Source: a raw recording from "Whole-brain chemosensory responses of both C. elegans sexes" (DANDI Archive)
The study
Adult C. elegans hermaphrodites and males (NeuroPAL strain with GCaMP6s in all neuronal nuclei) are held in a microfluidic chip while food, pheromone, odour, salt, osmotic and toxic cues flow past the nose in random order, each for 15 s followed by 45 s of buffer. It asks how chemosensory responses across the brain compare between the sexes.

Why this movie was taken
It is one recording of many, not chosen for what it shows and possibly uneventful. One adult hermaphrodite (20220403_h3) is folded in a U-shaped trap. Left panel: whole field, head on the right (nose up), tail on the left, mid-body out of view; green is GCaMP6s (brighter means more calcium), magenta a calcium-insensitive red marker of neuronal nuclei. Small specks along the body can be gut autofluorescence. Right panel: the same head enlarged 2x, GCaMP6s alone in gray. Isoamyl alcohol 1:1,000,000 (weak odour) is delivered from 15.4 to 30.5 s, its first presentation in the recording; buffer flows before and after. The clip has 160 frames, 0 to 59.77 s, about 0.38 s apart; 0.4 µm per pixel in the left panel. Each frame is a maximum projection of 23 spinning-disk confocal planes, so depth is lost and nuclei can overlap. Contrast is fixed; motion and bleaching are uncorrected.

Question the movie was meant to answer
Does GCaMP6s signal in any head or tail nuclei change when the odour arrives or is removed, and if so where and when?

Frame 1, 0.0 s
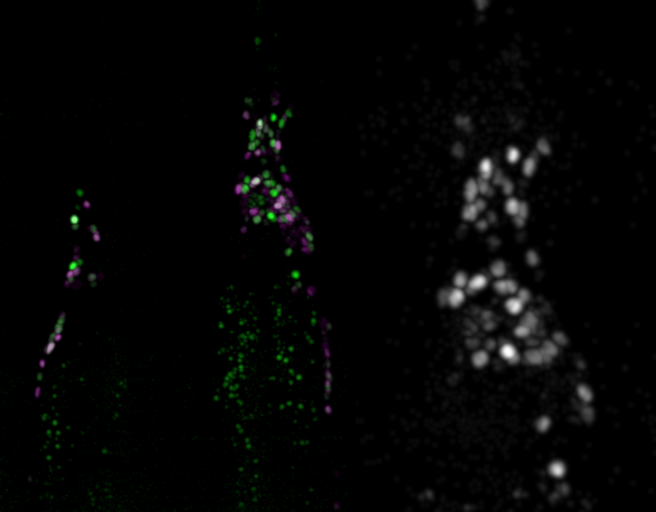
This adult's nervous system is 302 neurons, most of them packed in the head. An anterior group of nuclei and a larger posterior set of ganglia flank a nearly nucleus-free band, probably the nerve ring, where their processes synapse. Behind them, a thin file of nuclei leads into the ventral nerve cord, and separate clusters in the tail are probably the preanal and lumbar ganglia. The scattered GCaMP-channel specks behind the head lack the red marker and are most likely gut granules.

Chemosensory neurons lie in the posterior head ganglia but send cilia to the nose tip, where odorants bind G-protein-coupled receptors. In other work, isoamyl alcohol is sensed mainly by AWC, which odour inhibits, so its calcium falls during odour and rebounds at removal; AIY, AIB and other interneurons pass this on toward locomotor circuits. At this dilution, the test is whether a few neurons respond above the ongoing activity.

The worm is now in buffer, before any odour. GCaMP6s is already uneven: a handful of nuclei in both head groups and the tail shine strongly beside dim neighbours. That fits tonic activity in some cells, but expression level and overlapping nuclei also set brightness, so only changes over time can show activity.

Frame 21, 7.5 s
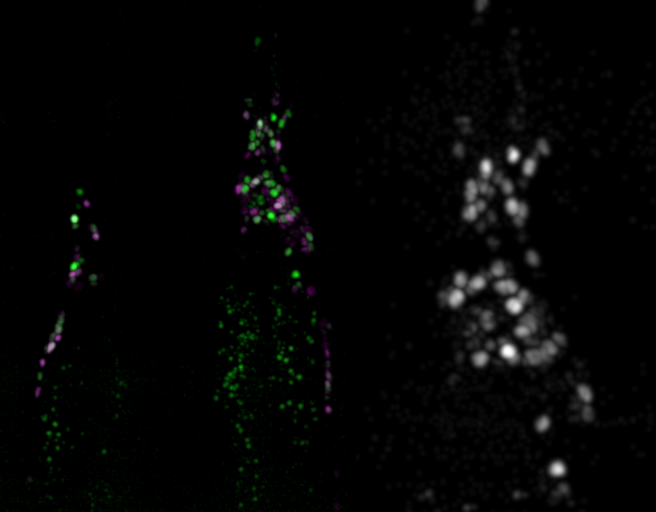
Several head neurons begin to lose signal together while the worm sits in buffer, so the network is changing without any odour. The clearest is a nucleus at the front edge of the posterior head ganglia, just behind the presumed nerve ring. Its GCaMP6s signal is steady for about 3 s, then drops by about a third by 7.5 s. A nucleus at the rear of the anterior group and some on the flank of the posterior ganglia fade with it.

The marker labelled calcium-insensitive also falls in these nuclei, so it does not confirm a pure calcium change. The head moves less than 0.1 µm sideways and neighbouring nuclei hold steady, which makes a general focus shift unlikely, though a small depth shift could dim selected cells. Calcium crossing into both channels is the other reading.

A coordinated decline fits neurons leaving an active state; in other recordings of restrained worms, command and motor neurons switch between long-lasting, opposed states [PMC13661047]. A fading response to an earlier cue is also possible, and position alone does not identify the cells. The main tail and other prominent head nuclei barely change.

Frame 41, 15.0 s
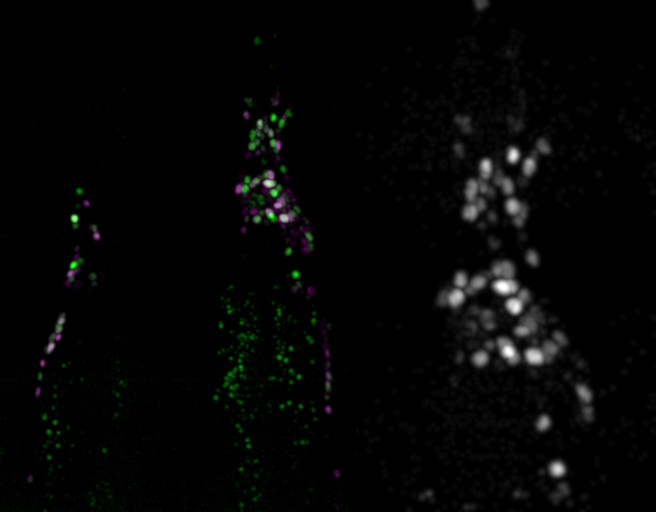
A set of neurons in head and ventral cord switches on in sequence while the worm is still in buffer, so the rise cannot be a response to the odour due at 15.4 s. A nucleus at the rear of the posterior head ganglia starts at about 7.5 s and gains about 2.5-fold in GCaMP6s. One near the front of the same ganglia follows from about 10 s and rises as strongly. Neighbours of both bright pairs and one anterior nucleus join. By 12–13 s, nuclei in the posterior ventral cord begin to rise, while the cells that faded earlier keep falling.

This ordered spread, with opposed groups, suggests a motor-command switch. In other work AVA is a backward-command neuron that rises as RME falls [PMC13661047], and it drives the A-type cord motor neurons [PMC5780044]; these cells could belong to that circuit, but position cannot prove it.

The marker labelled calcium-insensitive rises even more, although nuclei keep their places within about 0.1 µm. In one front-pair nucleus it nearly triples while GCaMP6s gains about a tenth. A nucleus drifting into view should brighten by similar factors in both, so that marker probably carries calcium signal itself, perhaps through exchanged labels.

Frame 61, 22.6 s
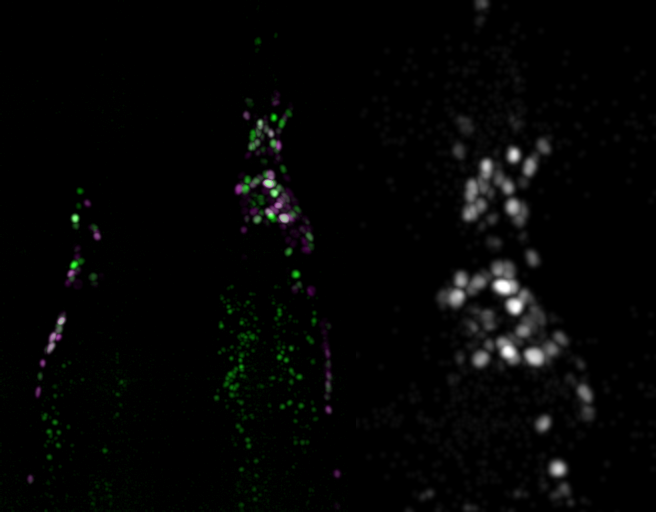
The state that began in buffer now occupies head and cord, and most of what rises during the first 7 s of odour continues it. The front and rear risers of the posterior head ganglia hold their GCaMP6s, and the more posterior cell of the front pair creeps up to a peak near 22.6 s. Posterior ventral-cord nuclei gain strongly: one already climbing nearly doubles its GCaMP6s, and its neighbour starts at about 15.5 s and more than doubles by 22.6 s. That start coincides with the odour, but the cell follows a cord sequence already under way, so it probably belongs to the motor state.

Two small head nuclei are better candidates for odour sensing. One at the rear of the anterior group and one in the rear part of the posterior ganglia leave quiet baselines at about 16 s. Their rise is clear in the marker labelled calcium-insensitive, which has been following activity in other cells; GCaMP6s gains little. Overlap with neighbours and a single trial keep this tentative.

AWC inhibition from an already low level would leave little room for a visible fall, and the dilution may recruit few cells.

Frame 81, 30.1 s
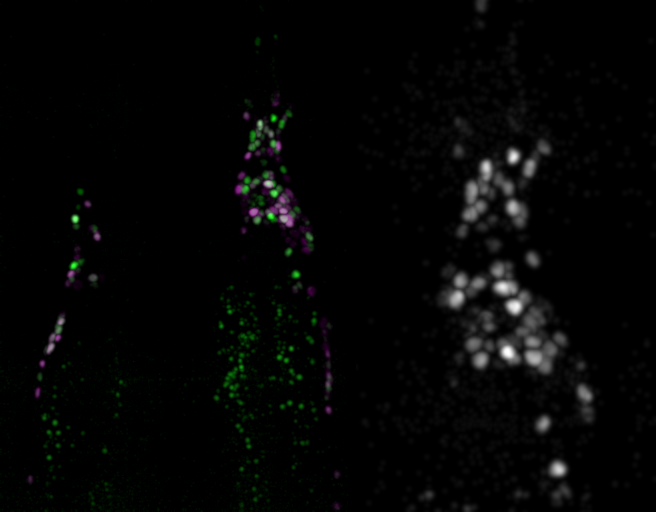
The network switches state about 9 s into the odour. Within about a second of 24.8 s, a new set of nuclei begins to rise together: several at the rear and flank of the posterior head ganglia and one at the edge of the anterior group. Over the same seconds the group that ramped up in buffer starts to fall; by 30.1 s the front and rear risers have lost roughly a third of their GCaMP6s, and the posterior cord nuclei fall with them. Several of the new risers had faded during the ramp, so the two sets behave as opposed populations, as backward- and forward-command groups do in other work [PMC13661047].

The marker labelled calcium-insensitive changes with GCaMP6s, and more strongly. Slight movement alone is a poor explanation: the head has shifted only about 0.1 µm when the switch begins and 0.24 µm by 30.1 s, and neighbouring nuclei change in opposite directions.

The long-bright rear cell and the posterior cell of the front pair remain bright. The two small nuclei that rose with the odour stay high. The switch itself comes too late to be a direct sensory response and could equally be spontaneous.

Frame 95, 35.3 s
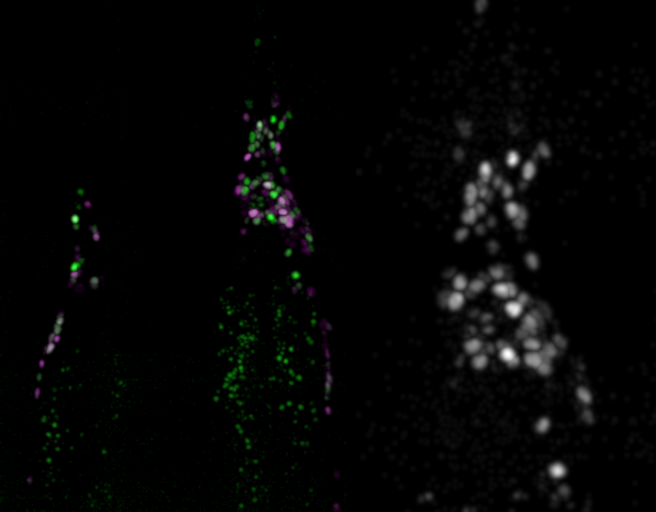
Two small head nuclei switch off as the odour leaves, the closest match to an odour response so far. The one at the rear of the anterior group begins to fall within a second of 30.5 s, and the one in the rear part of the posterior ganglia follows from about 31 s; both lose about half or more by 35.3 s. They also rose about half a second after odour onset, so they could be ON-type sensory cells or partners. The changes are seen mainly in the marker labelled calcium-insensitive, one nucleus overlaps its neighbours, and a single trial allows coincidence.

No cell flares abruptly as AWC does in other work, rising within 1 s of removal and peaking within 10 s [PMC3426523]. A dim nucleus in the middle of the posterior ganglia creeps up from about 31–33 s and steepens near 35 s. The brighter flank nuclei that seem to follow removal began rising near 25 s, before it.

The ramped-up group does not persist: the front and rear risers and the posterior cord keep losing GCaMP6s across the removal. The long-bright rear cell and the posterior front-pair cell stay bright, as they were from the start. The head is also creeping, about 0.7 µm so far.

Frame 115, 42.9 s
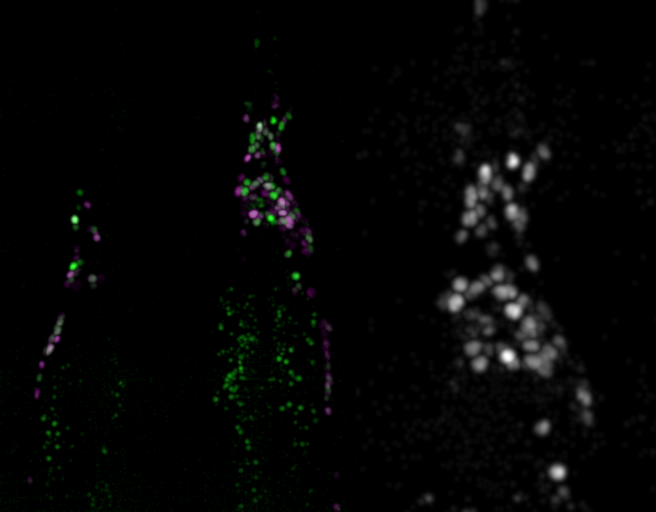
The earlier motor state keeps decaying while one neuron reaches a delayed peak. The dim nucleus in the middle of the posterior head ganglia, which began to rise after odour removal, climbs steeply and peaks at about 42.5 s; its GCaMP6s nearly doubles, and the marker labelled calcium-insensitive gains about sixfold. It is a candidate off-response, but a peak 12 s after removal is slower than the AWC rebound, which in other work peaks within 10 s [PMC3426523]. Another posterior nucleus begins rising only at about 37 s, so late rises also occur without a cue.

The front and rear cells that ramped up in buffer lose more GCaMP6s, as do the posterior cord nuclei. Their slow, smooth fall fits calcium being cleared after the active state ended, with slow nuclear GCaMP6s stretching the tail. Of the set that switched on near 25 s, some flank cells hold and others begin to slip.

The long-bright rear cell, the posterior front-pair cell and the main tail nuclei remain largely steady. The head has crept to about 1.1 µm, which cannot account for cells beside each other rising and falling.

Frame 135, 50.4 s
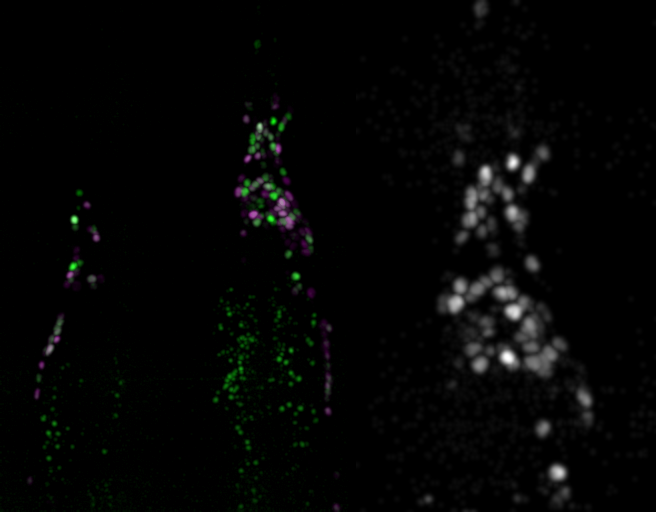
The neurons that were active earlier go on relaxing, 20 s after the odour left. The candidate off-cell in the middle of the posterior head ganglia loses about half of its signal by 50.4 s, so its rise was a transient rather than a lasting shift. The more anterior nucleus of the front pair also continues down and is now close to its level before the ramp, while its posterior partner and the long-bright rear cell barely change. The two members of that pair therefore follow different courses.

The rear nucleus across from the long-bright cell, one of those that switched on late in the odour, loses roughly a fifth of its GCaMP6s. Its other marker is at the display ceiling and cannot confirm this, but the gradual fall fits a cell returning from an active state.

No head or tail nucleus starts an abrupt new response here. A solitary nucleus behind the head keeps steady GCaMP6s while the marker labelled calcium-insensitive goes on climbing, with no change in its size; depth drift cannot do that, which again suggests that marker reports calcium.

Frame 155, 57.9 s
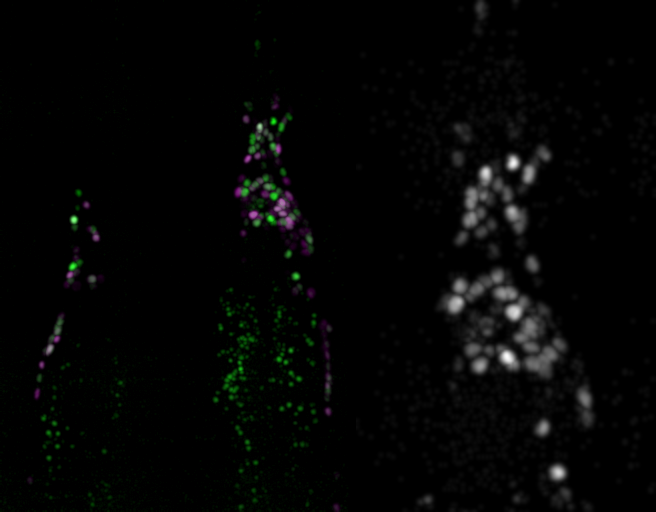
The network settles near its starting pattern 27 s after the odour was removed, with one exception. A flank nucleus of the posterior head ganglia that had fallen since late in the odour recovers: its GCaMP6s gains about a third and the marker labelled calcium-insensitive rises further. This is too late to follow removal and is probably ongoing network activity.

The long-bright rear cell and the posterior cell of the front pair keep the GCaMP6s they had at the outset. The front and rear cells that ramped up in buffer are back close to their initial levels, as are the posterior cord nuclei, so their active state was a transient that began before the odour, started to collapse during it and ended after it. The rear nucleus that slipped earlier does not fall further, and the candidate off-cell is almost back to rest.

This timing suggests an internally driven state in most of the active cells. A few small nuclei changed near odour arrival or removal; identified traces over repeated presentations would show whether they respond to it.

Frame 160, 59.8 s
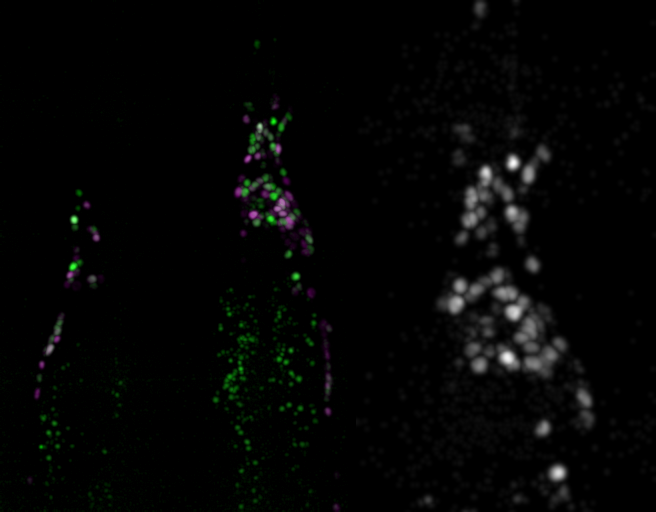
The head and tail networks do not visibly change over these last 2 s, about 29 s after the odour left. The long-bright rear cell and the posterior cell of the front pair keep their GCaMP6s signal, and the cells that ramped up in buffer stay near their initial levels. Small differences among faint nuclei are no larger than frame-to-frame flicker.

Two seconds is too short to reveal the slow decline of a nuclear calcium signal, so this steadiness cannot show whether the long-bright cells are firing or simply have a high baseline. It does show that no late transient closes the clip. The answer for this first presentation is therefore cautious: no strong or widespread odour response is visible, a few small nuclei are candidates by their timing, and a weak or hidden response in AWC or its partners cannot be excluded.

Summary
Chemosensory neurons send cilia to the nose tip and pass signals through nerve-ring interneurons to motor circuits. In buffer, one set of head nuclei faded from about 3 s, and another rose from about 7 to 13 s, joined by posterior cord nuclei. This state peaked near 15–23 s. At about 25 s, mid-odour, the risers began to fall and several faded nuclei rose together. By the end the first risers were near their starting levels. The two cells brightest throughout were already bright at 0.0 s.

One caution affects every reading. The marker labelled calcium-insensitive changed up to sixfold or more in single nuclei, beyond the change in GCaMP6s. A solitary nucleus gained fourfold in it with steady GCaMP6s, size and place. In many nuclei GCaMP6s changed by about 7% of the change in that marker, as bleed-through would. In other recordings of this set it steps at food or sorbitol delivery. The labels are probably exchanged, though the raw channels would have to confirm this.

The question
The movie answers this partly. Most change was not locked to the odour: it began before 15.4 s or turned near 25 s. Two small head nuclei, one at the rear of the anterior group and one in the posterior ganglia, rose at about 16 s and fell from about 31 s, mainly in the marker above. Another posterior nucleus rose from 31–33 s and peaked at 42.5 s, slower than the AWC rebound in other work [PMC3426523]. A cord nucleus started near 15.5 s but joined a sequence already running. In one trial with frequent spontaneous switches, and as many matches at some arbitrary times, these are only candidates. AWC was not identified.

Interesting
1. Two opposed populations traded places at about 25 s, and the cord followed the first. They may be backward and forward command groups, opposed in other work [PMC13661047]. Confidence is moderate for the switch, low for identity. NeuroPAL identities and traces across the recording would test it.

2. The active state ended during the odour. Odour might shorten it, or it may simply have ended. Confidence is low. Repeated odour and buffer-only trials, sorted by network state at onset, would separate these.

3. The head crept about 1.3 µm, mostly after 27 s, whereas the main changes in signal began earlier. The creep is fairly certain, its cause unknown: muscle contraction or passive settling. Three-dimensional nuclear tracking beside muscle calcium imaging would tell.

